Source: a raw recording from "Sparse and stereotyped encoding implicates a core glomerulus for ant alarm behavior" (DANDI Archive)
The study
The authors image odour-evoked calcium signals in the antennal lobe, the brain's first smell centre, of living clonal raider ants (Ooceraea biroi). They ask how alarm pheromones are represented across glomeruli and how alike this is between individuals.

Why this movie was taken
It is one of many recordings in which different ants receive alarm pheromones, general odorants or paraffin oil (negative control); it was not chosen for what it shows. Here a worker 97-104 days into adulthood receives the alarm pheromone 4-methyl-3-heptanol (3%) from 2.3 to 7.3 s. GCaMP6s is in olfactory sensory neuron axons (ObirOrco-QF2, 15xQUAS-GCaMP6s) and brightens as calcium rises. Right antennal lobe, two-photon; up is lateral, right anterior, though the picture may be rotated or mirrored. Left: fluorescence, fixed contrast, dim planes brightened. Right: largest dF/F among planes against the first two volumes, black 0% or less to white +150%; falls are not shown, and movement or depth drift can cause speckle, patches or bright edges. Maximum projection of 8 of 33 planes (35-140 µm deep), so depth is lost; sideways shifts corrected, bleaching not. 40 volumes, about 1.2 s apart, 0-47.18 s; 0.385 µm per pixel.

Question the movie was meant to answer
Does fluorescence in the antennal lobe change around the odour pulse and, if so, where, when and for how long?

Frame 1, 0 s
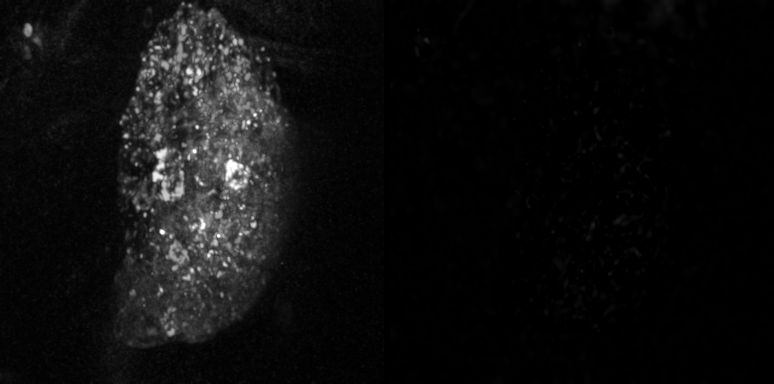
The antennal lobe is resting, about two seconds before the pheromone arrives. Olfactory sensory neurons in the antenna send their axons here, and in insects generally those expressing the same receptor converge on one glomerulus, where they contact projection neurons and local interneurons. Clonal raider ants have roughly 500 glomeruli [PMC11265976], an expansion tied to chemical communication. Here GCaMP6s sits only in Orco-expressing sensory axons, so the signal reports presynaptic input to the lobe rather than its output.

When an odorant binds its receptor, the receptor-Orco channel depolarizes the neuron, spikes travel to the axon terminals, and calcium enters through voltage-gated channels. The experiment asks which glomeruli receive that input when 4-methyl-3-heptanol, a nestmate danger signal, reaches the antenna.

Sensory axon arbors fill the lobe with diffuse neuropil fluorescence, studded with dense puncta. The puncta could be swollen varicosities, strongly expressing terminals or, in a worker this old, autofluorescent granules. Two much larger clumps, bright beads around a darker core, look more like single glomeruli rimmed by strongly labelled axons; honeybee sensory axons also keep mainly to the outer part of a glomerulus [PMC4148592]. Resting brightness alone cannot reveal activity. The dF/F map is nearly empty, but this volume belongs to the baseline itself, so that cannot rule out steady spontaneous firing.

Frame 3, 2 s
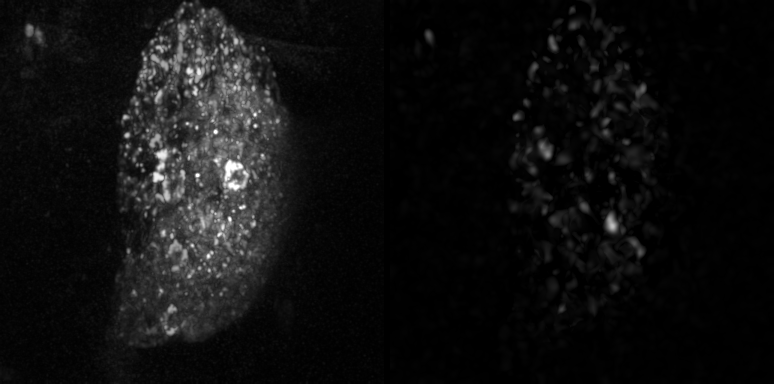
The brain probably shifted in depth just as the pheromone valve opened, so this volume is not yet convincing evidence of a sensory response. At about 2.4 s the pheromone has barely begun to flow. It must still reach the antenna and open receptor-Orco channels, and spikes must then load the axon terminals with calcium.

The dF/F map goes from nearly empty to many small patches scattered across the whole lobe. In the same volume the resting anatomy changes: some puncta vanish, others appear, and one of the bright axon clumps loses much of its outline. A small bright body outside the lobe also gains signal. Odour-driven calcium should brighten particular glomeruli without rearranging the surrounding puncta, whereas a muscle twitch or pulsation of the brain would do both.

The brightest patch, in the central lobe, could include early input to one glomerulus. It would need to persist and fill a glomerular shape in later volumes to support that reading.

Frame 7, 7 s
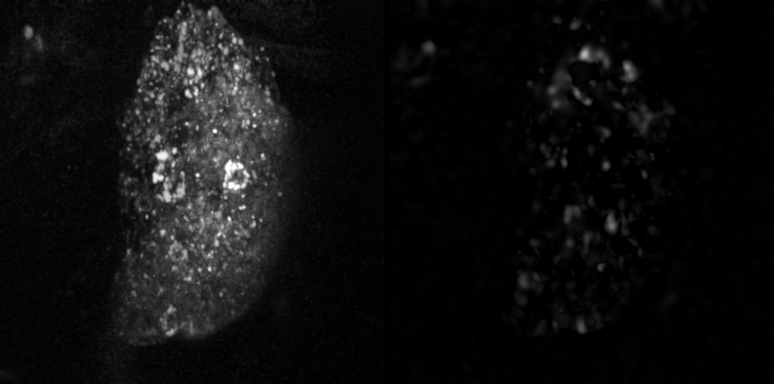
The sensory axons of one small region in the central lobe are probably loading calcium in response to the pheromone. The patch left uncertain at 2 s is brightest near 4 s, when almost all the surrounding flecks have faded and the axon puncta are back near their baseline arrangement. Motion explains that isolated, glomerulus-sized signal poorly, so the earlier note's early-input reading now gains support, although one trial cannot exclude spontaneous firing. Such sparse input would fit a receptor tuned to 4-methyl-3-heptanol.

The patch then weakens but persists through 7 s, while odour is still flowing. Receptor adaptation or presynaptic inhibition could cause this decline, but so could brain movement. By 6 s the flecks of 2 s return in nearly the same places, suggesting the same displacement. At 7 s the pattern changes: puncta along one margin fade, and patches edge a dark gap toward the lateral end. These new patches therefore cannot yet be counted as glomerular recruitment.

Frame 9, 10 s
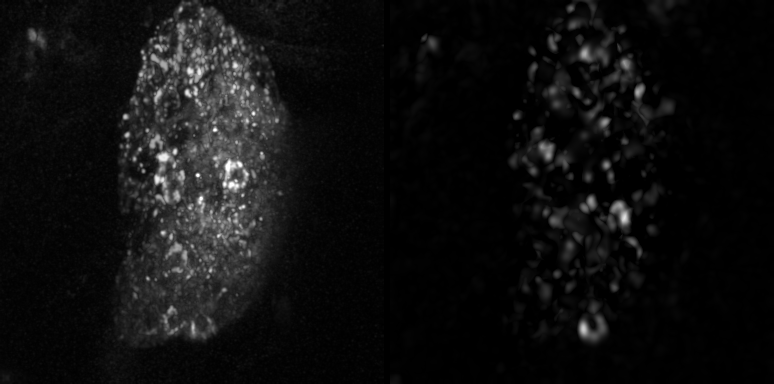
The sensory axons of a central cluster begin a strong calcium rise just after the pheromone valve closes at 7.3 s, even though the lobe is also sliding in depth. A small spot climbs from about 15% at 7 s to 55% at 8 s and 67% at 10 s, and its resting fluorescence nearly doubles. Beside the early patch, a new hook appears at 8 s and reaches roughly 75-105% by 10 s. The early patch itself keeps fading and both are visible at 8 s, so the hook probably marks different axons, perhaps a neighbouring glomerulus. Slow odour delivery, or receptors that respond slowly, could explain so late a start.

Displacement accounts for much of the rest. Flecks multiply over the whole lobe by 10 s while axon puncta rearrange and the bright body outside the lobe changes shape; calcium entering terminals would brighten axons in place.

A ring about 10 µm wide at the medial end also strengthens steadily from 7 to 10 s, as the central cluster does. Honeybee sensory axons keep mainly to the outer part of a glomerulus [PMC4148592], so an active one could look hollow. Bright outlines emerge there in the fluorescence too, which could be those axons filling with calcium or a rim entering the imaged planes.

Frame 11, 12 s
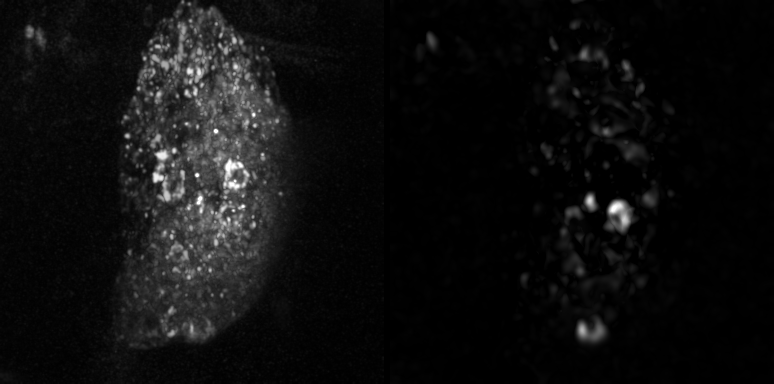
The sensory axons of the central cluster are still gaining calcium almost 5 s after the valve closed. The lobe-wide patches are nearly unchanged at 11 s, then most weaken by 12 s. One axon clump regains a clean outline and many puncta rearrange in the same volume, so the brain has probably moved back toward its baseline depth. The central hook instead brightens and fills out as the motion artefact recedes, and its smaller neighbour rises to about 90%, which supports a genuine response. The bright cap lies roughly 6 µm from the centre of the patch that flashed at 4 s and has faded, so it may be an adjacent glomerulus or another set of terminals rather than the same one.

A signal still rising at this time cannot be slow GCaMP6s decay; it needs continued firing, probably from lingering odour or from sensory neurons that keep spiking after the pulse. In fruit flies some sensory axons also stay active after odour offset [PMC5960692]. The medial ring weakens on one side and strengthens on the other, so it too probably contains real input. Caution remains, because the body outside the lobe still shows apparent gain and the axon pattern has not settled.

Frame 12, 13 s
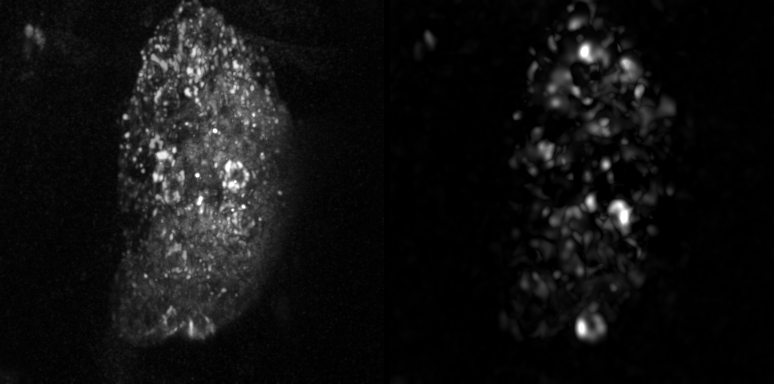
The brain has probably shifted in depth again about 6 s after the valve closed, and the sensory axons of the central region probably still hold raised calcium. Within one volume, dF/F patches return across the lobe while one axon clump loses the clean outline it had at 12 s and puncta along the lateral half rearrange. A lobe-wide burst of sensory firing should brighten these terminals in place, so displacement explains most of the new patches better. Muscle contraction or haemolymph pulsation could drive it.

The central patch and its smaller neighbour stay bright through both the collapse and the return of the surrounding patches, which strengthens the case for sustained input, although the patch's internal pattern changes.

The medial ring closes and brightens as displacement returns, while bright outlines sharpen there in the fluorescence, so depth sets part of its brightness. Yet it began to rise together with the central cluster and stayed bright when the flecks receded at 12 s. Active axons in a glomerulus's shell, seen more fully at this depth, therefore remain a good explanation.

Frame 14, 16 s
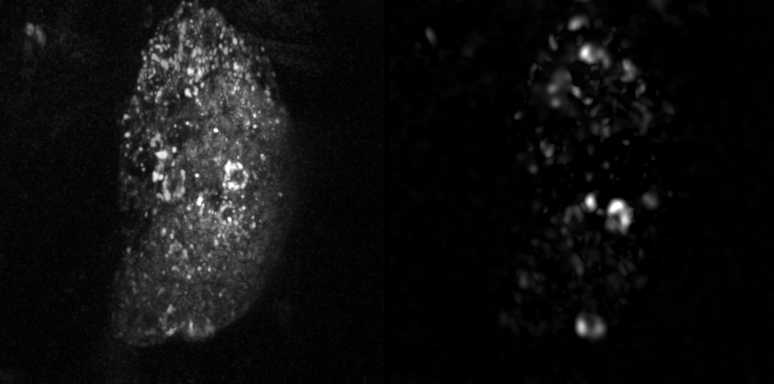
The sensory axons of the central region probably still hold raised calcium about 9 s after the valve closed. The lobe barely changes at 15 s; then, in one volume, most scattered dF/F flecks fade and many axon puncta rearrange, so the brain has probably moved back toward its baseline depth, as at 12 s. Through this second retreat the central patch stays bright and rounds out into a curved, glomerulus-sized shape, and its smaller neighbour persists. Continued firing or lingering pheromone could sustain this input. However, puncta now outline a dark core near the same place, so some of the added shape may be anatomy entering the imaged planes.

The medial ring dims and fills in as its fluorescent outlines weaken, which supports displacement, but it keeps much of its signal, so real input there remains open. Several lateral patches also outlast the fading flecks; these could be additional responding glomeruli or residual displacement.

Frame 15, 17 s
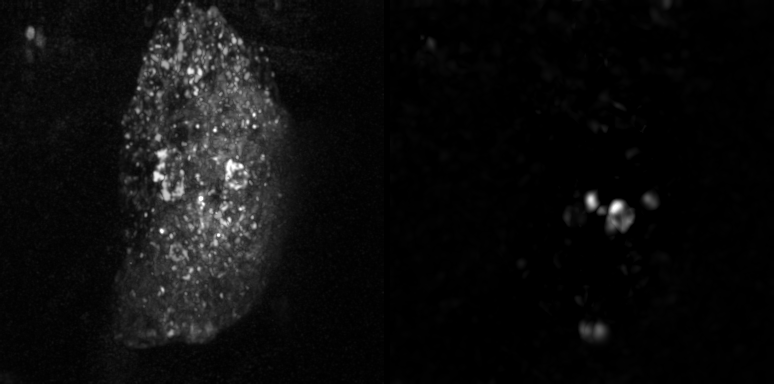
The sensory axons of a small cluster of glomerulus-sized regions most likely still hold raised calcium almost 10 s after the valve closed. In one volume nearly all the scattered dF/F flecks vanish and both large axon clumps regain firmer outlines, so the brain has probably returned close to its baseline depth. With that background gone, the central patch, about 12 by 10 µm, its smaller neighbour and another spot on the opposite side of the patch stand out, and a faint ring lies beyond the neighbour. This is the strongest evidence so far for sparse pheromone-evoked input.

The central patch keeps a bright cap over a dimmer, mottled body, which could reflect uneven axon terminals or glomeruli stacked in depth. The lobe was also near baseline depth at 4 s, when the cap was dark and only the early patch was bright, so the cap's axons were probably recruited later.

The medial region also persists, dimmer and split in two, which makes real input there likely even though its ring shape depends on depth. The lateral patches left open at 16 s disappear with the flecks, so they were probably mostly displacement.

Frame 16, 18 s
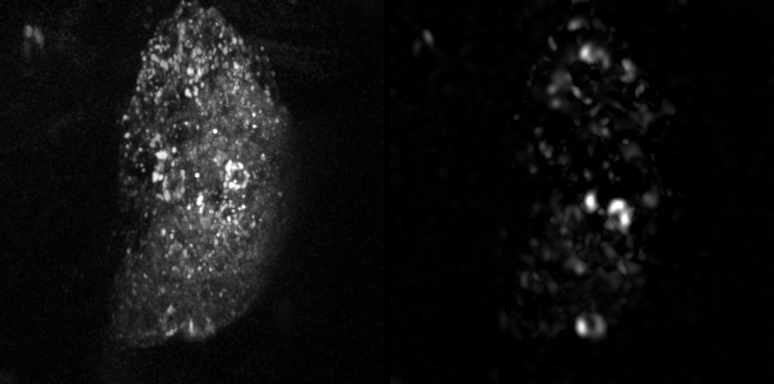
The brain has probably shifted in depth again, about 11 s after the valve closed, while the sensory axons of the central cluster most likely still hold raised calcium. In one volume dF/F patches return across the lobe, puncta fade along one margin, and the body outside the lobe changes shape. The lateral patches reappear with this shift, supporting the view that they are mostly displacement.

The central patch and its smaller neighbour keep their places but brighten, and the patch's cap extends down one side. Renewed firing could do this, but a different depth through the same active terminals is likelier. The spot on the opposite side holds its level of about 40% through the shift, which favours real input there, and the faint ring beyond the neighbour merges into surrounding patches.

The medial region turns from a split patch back into a bright ring as outlines sharpen there in the fluorescence. Its shape and strength therefore seem to follow depth, but its persistence at 17 s, near baseline depth, suggests that some real input lies beneath.

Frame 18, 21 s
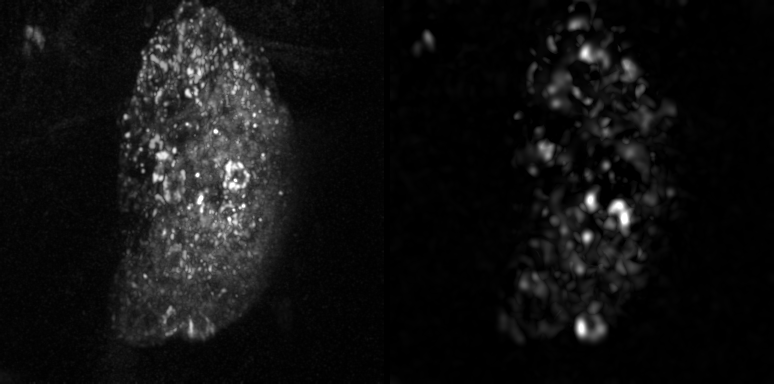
The sensory axons of the central cluster are at or near their highest calcium about 13 s after the valve closed, while the brain moves further from its baseline depth. The smaller neighbour reaches about 134%, up from 111% at 17 s, and the patch remains a hook around a dimmer core. Such a late peak long after the pulse points to continued firing or lingering pheromone, although a depth offset that keeps brighter axons in view could add to it.

The surrounding dF/F patches strengthen by 19 s, including broad, dim ones, and gain only a little more by 21 s, while puncta subtly rearrange. A step in depth followed by a pause explains this better than delayed recruitment of many glomeruli. A compact spot medial to the neighbour also emerges and brightens; it could be late input, but it rises with that displacement.

The medial ring persists, now heavier on one side with outlines still sharp in the fluorescence, so input and anatomy remain mixed there.

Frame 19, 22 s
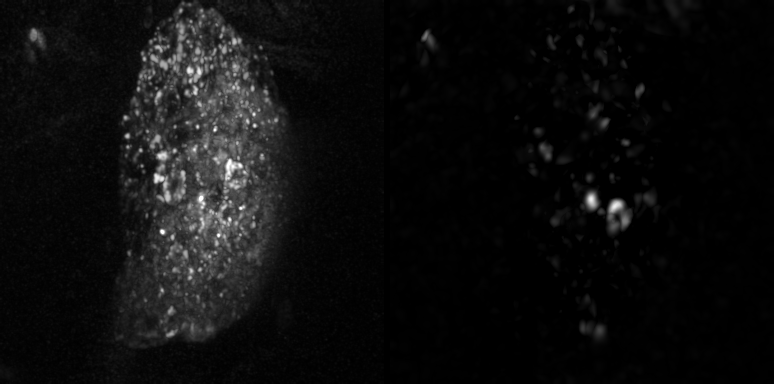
The sensory axons of the central patch and its smaller neighbour most likely still hold raised calcium about 15 s after the valve closed. In one volume nearly all the surrounding dF/F patches collapse and many puncta rearrange, so the brain has probably moved back near its baseline depth, as at 17 s. The two signals stay in place at more than 100%, which weakens the 21 s alternative that a lasting depth offset alone keeps them bright. Continued firing or lingering pheromone remains possible.

The patch returns to a bright cap over a dimmer, mottled body around a dark core. Its repeated change of form with displacement suggests that the hook at 21 s was a different depth through the same region, and a faint spot persists on its far side. The compact spot medial to the neighbour vanishes, so it was probably displacement rather than late input.

The medial ring shrinks to two dim spots as its outlines weaken, so depth governs how much of it is seen. It does not vanish as the lateral patches do, which leaves room for real input beneath. The body outside the lobe still shows gain, so the return is incomplete.

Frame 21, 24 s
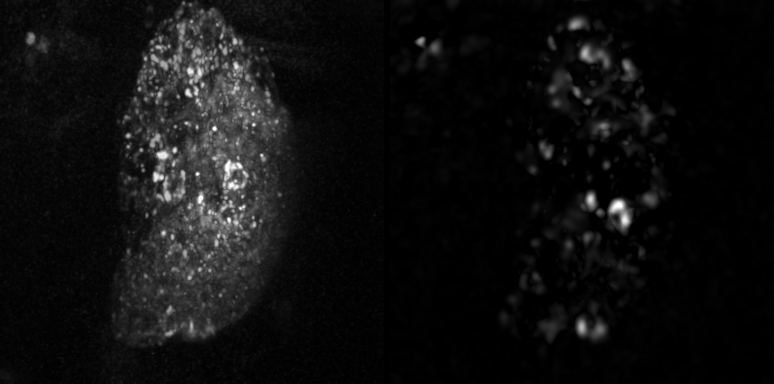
The sensory axons of a small, repeatable cluster most likely still hold raised calcium about 17 s after the valve closed, before the brain probably shifts in depth again. At 23 s the scattered dF/F flecks nearly vanish and the body outside the lobe loses part of its apparent gain, so the return begun at 22 s looks more complete. The central patch, its smaller neighbour, a tiny spot between them and the far-side spot then stand out, much as at 17 s. Recovering this layout near baseline depth favours sustained input to several glomeruli.

The medial region brightens at 23 s while displacement recedes, which displacement cannot easily explain and which favours real input there.

By 24 s patches return across the lobe, many puncta rearrange and the outside body changes shape, which fits displacement better than late recruitment. The central patch becomes a hook again, and the medial region brightens into a partial ring, probably another depth through the same terminals.

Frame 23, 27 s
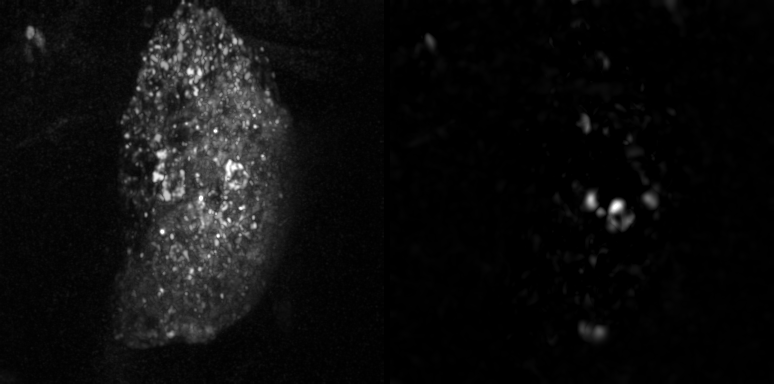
The sensory axons of the same small cluster most likely still hold raised calcium about 19 s after the valve closed, as the brain probably returns near its baseline depth. At 25 s the scattered dF/F patches only rearrange, with lateral ones dimming and others appearing around the cluster; by 27 s nearly all have collapsed as axon puncta shift.

The central patch, its smaller neighbour, the tiny spot between them and the far-side spot remain in place. The far-side spot holds its brightness while its surroundings go dark, which strengthens its case as a separate responding glomerulus. The patch changes from a hook to a bright cap over a dimmer body around a dark core, again fitting a depth change through the same terminals.

The medial region dims to a joined pair of spots but persists, so anatomy probably adds to real input there. An isolated lateral spot is new and unproven, because the body outside the lobe still shows gain.

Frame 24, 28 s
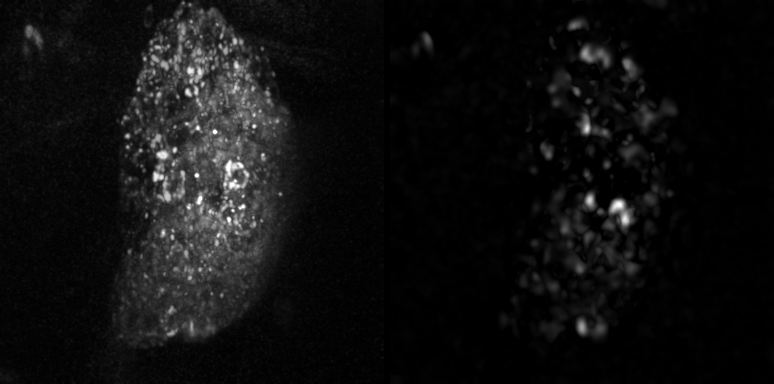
The sensory axons of the central patch and its smaller neighbour most likely still hold raised calcium about 21 s after the valve closed, while the brain probably shifts in depth again. In one volume dF/F patches return across the lobe, densest at the lateral end and medial to the cluster, as many axon puncta fade or rearrange and the body outside the lobe changes shape. New firing would not redraw these structures together.

The patch's cap again extends down one side while the opposite side of its body dims, the same hook seen in earlier shifts, so a different depth through the same terminals is likelier than renewed firing. The neighbour, less sensitive to these shifts, is slightly dimmer than at 23 s, a first hint that input is waning. The far-side spot dims as displacement returns. Being clearest near baseline depth, it is hard to explain as displacement, which favours real input there.

The lateral spot that was new at 27 s brightens along with its surroundings, pointing mainly to displacement. The medial pair becomes uneven as an outline sharpens there in the fluorescence, so its input and anatomy remain mixed.

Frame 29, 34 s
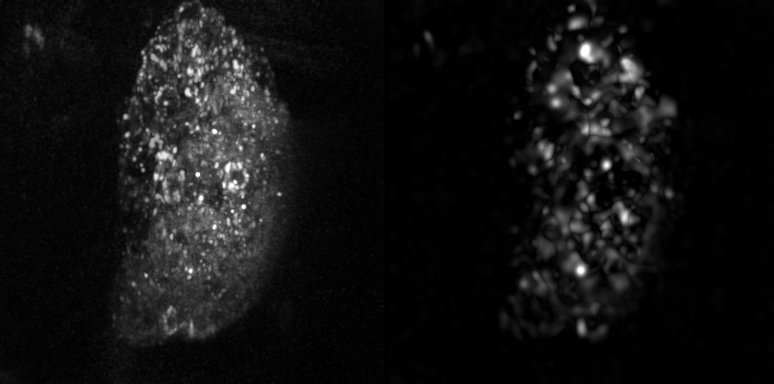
The sensory axons of the central cluster are losing calcium by about 25 s after the valve closed. The smaller neighbour, which earlier held steady through depth shifts, falls in every volume from about 91% at 28-29 s to 65% at 34 s, close to half its peak of 134%. The central patch holds its level at 29 s, weakens at 30 s, partly recovers at 31 s, and by 33 s is a thin, dimmer hook. At 33 s the surrounding dF/F patches have mostly collapsed in the medial half, a state in which the cluster previously stood out brightly. Bleaching is an unlikely cause, because the lobe's overall fluorescence hardly changes over these volumes; falling input is the simpler reading, with movement adding scatter.

At 30 s the medial pair almost vanishes and lateral patches fade while the body outside the lobe brightens; the medial signal then returns, weaker than before. That suits a depth or tilt change on top of the same decline.

At 34 s patches cover the lobe more strongly than at 28 s as puncta rearrange and outlines emerge at the medial end. Displacement remains likelier than delayed recruitment, and it fragments the central patch's outline.

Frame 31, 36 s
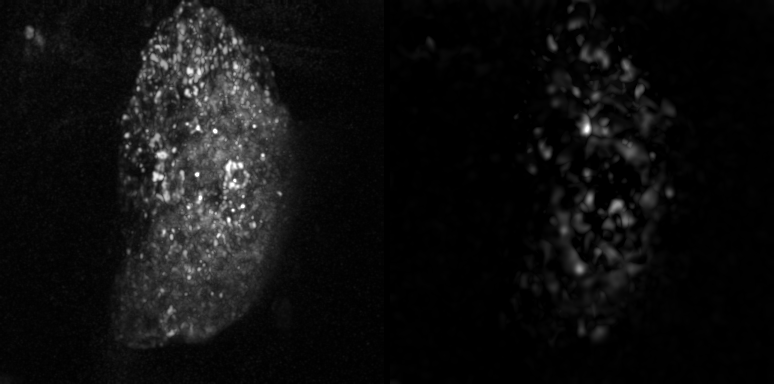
The brain has probably moved part of the way back toward its baseline depth about 29 s after the valve closed, and the sensory axons of the central cluster hold clearly less calcium than before. The lobe changes little at 35 s, with patches slightly stronger. Within the next volume most dF/F patches dim or vanish, while axon puncta rearrange, outlines at the medial end weaken and the body outside the lobe changes shape. Terminals clearing calcium would dim in place, so displacement explains this abrupt collapse better.

As the background clears, the patch's cap, its neighbour and the far-side spot reappear in their old places, but dimmer: the cap is near 75% and the neighbour near 50%, against 110-125% at 22 and 23 s. The same glomeruli therefore still seem to carry a fading input.

An equally strong spot in the lateral half sharpens in this same volume beside a newly visible punctum, so it is probably anatomy rather than late input. The medial region shrinks to a dim spot as its outlines weaken, in step with the fading centre as well as with the return.

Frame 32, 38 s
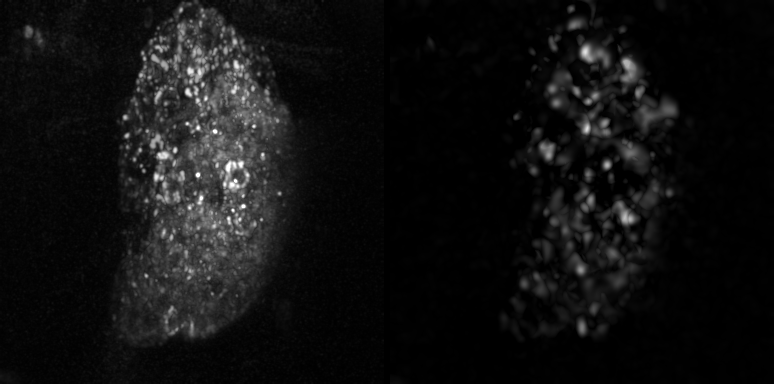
The brain has probably shifted in depth again about 30 s after the valve closed, so the returning dF/F patches are poor evidence for new sensory input. They strengthen across the lobe, most at the lateral end and along one margin, while the anatomy is redrawn: one axon clump opens into a clear ring of puncta around a dark core, outlines sharpen at the medial end and the lobe's edge becomes notched there. Axons loading calcium would brighten without reshaping the lobe's border.

In the central region the cap dims while the limb beside it brightens, the cap-to-hook change of earlier shifts in a weaker form. A different depth through the same terminals explains this better than renewed firing. The signal is now no stronger than several lateral patches, and the neighbour, near 58%, is less than half its peak, so the fading seen since about 30 s continues. The lateral spot that was strong at 36 s dims while its surroundings brighten, so it follows neither the odour nor a lobe-wide rise, consistent with anatomy.

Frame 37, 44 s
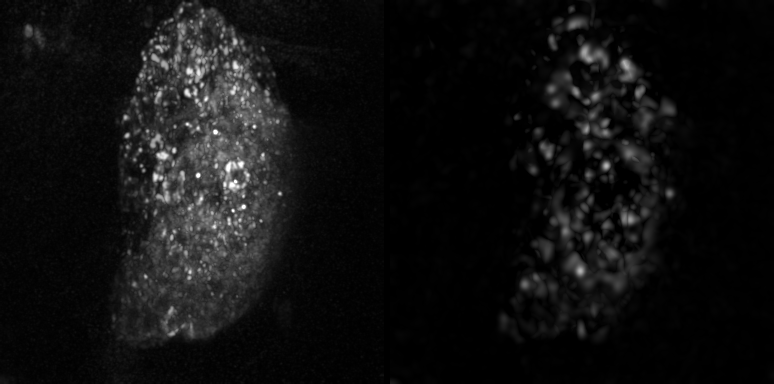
The brain most likely keeps shifting and perhaps tilting up to about 36 s after the valve closed, and no new pheromone response can be separated from that motion. The lateral half's dF/F patches fade at 39 s, return strongly in nearly the same places from 40 to 42 s, then dim by 44 s. Over the same volumes the large axon clump closes from a ring of puncta into a fuller cluster, then partly reopens. A sensory burst would brighten these terminals without changing their outline.

The two halves do not follow each other: a spot in the medial half survives the lateral dimming at 39 s, vanishes at 42 s while lateral patches stay bright, and is back at 44 s. Such one-volume loss and recovery suits depth movement better than calcium clearance.

A compact spot beside the axon clump brightens through 42 s and then weakens; it may be the clump's edge. A faint cap and neighbour, near 50-60%, are still in place at 39 s. By 41 to 44 s the cap has dropped to about 20% and the neighbour to 30-40%, so the central input has largely faded, although misalignment blurs the exact end.

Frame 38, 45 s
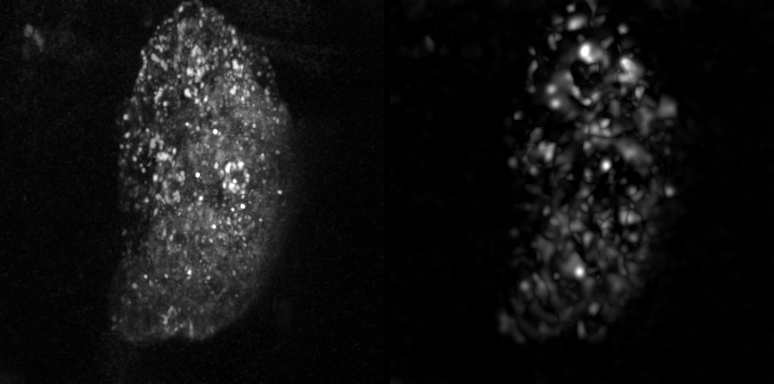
The brain has probably shifted in depth once more, about 38 s after the valve closed, and the sensory axons show no convincing new response to the pheromone. Lateral dF/F patches mostly brighten where they already were at 44 s, including those around a dark gap. In the same volume puncta rearrange, outlines at the medial end weaken and the body outside the lobe regains slight apparent gain. Odour-evoked calcium should not affect all of these together.

The compact spot beside the axon clump brightens again while the clump's puncta change outline only slightly. Its rise, fall and return alongside the lateral patches fit the clump's edge moving through the imaged planes, though a brief spontaneous burst cannot be excluded. The medial-half spot also sharpens, but broader patches near the medial end break up and dim, so the lobe is not rising uniformly. The earlier cap or hook is still missing, consistent with faded central input.

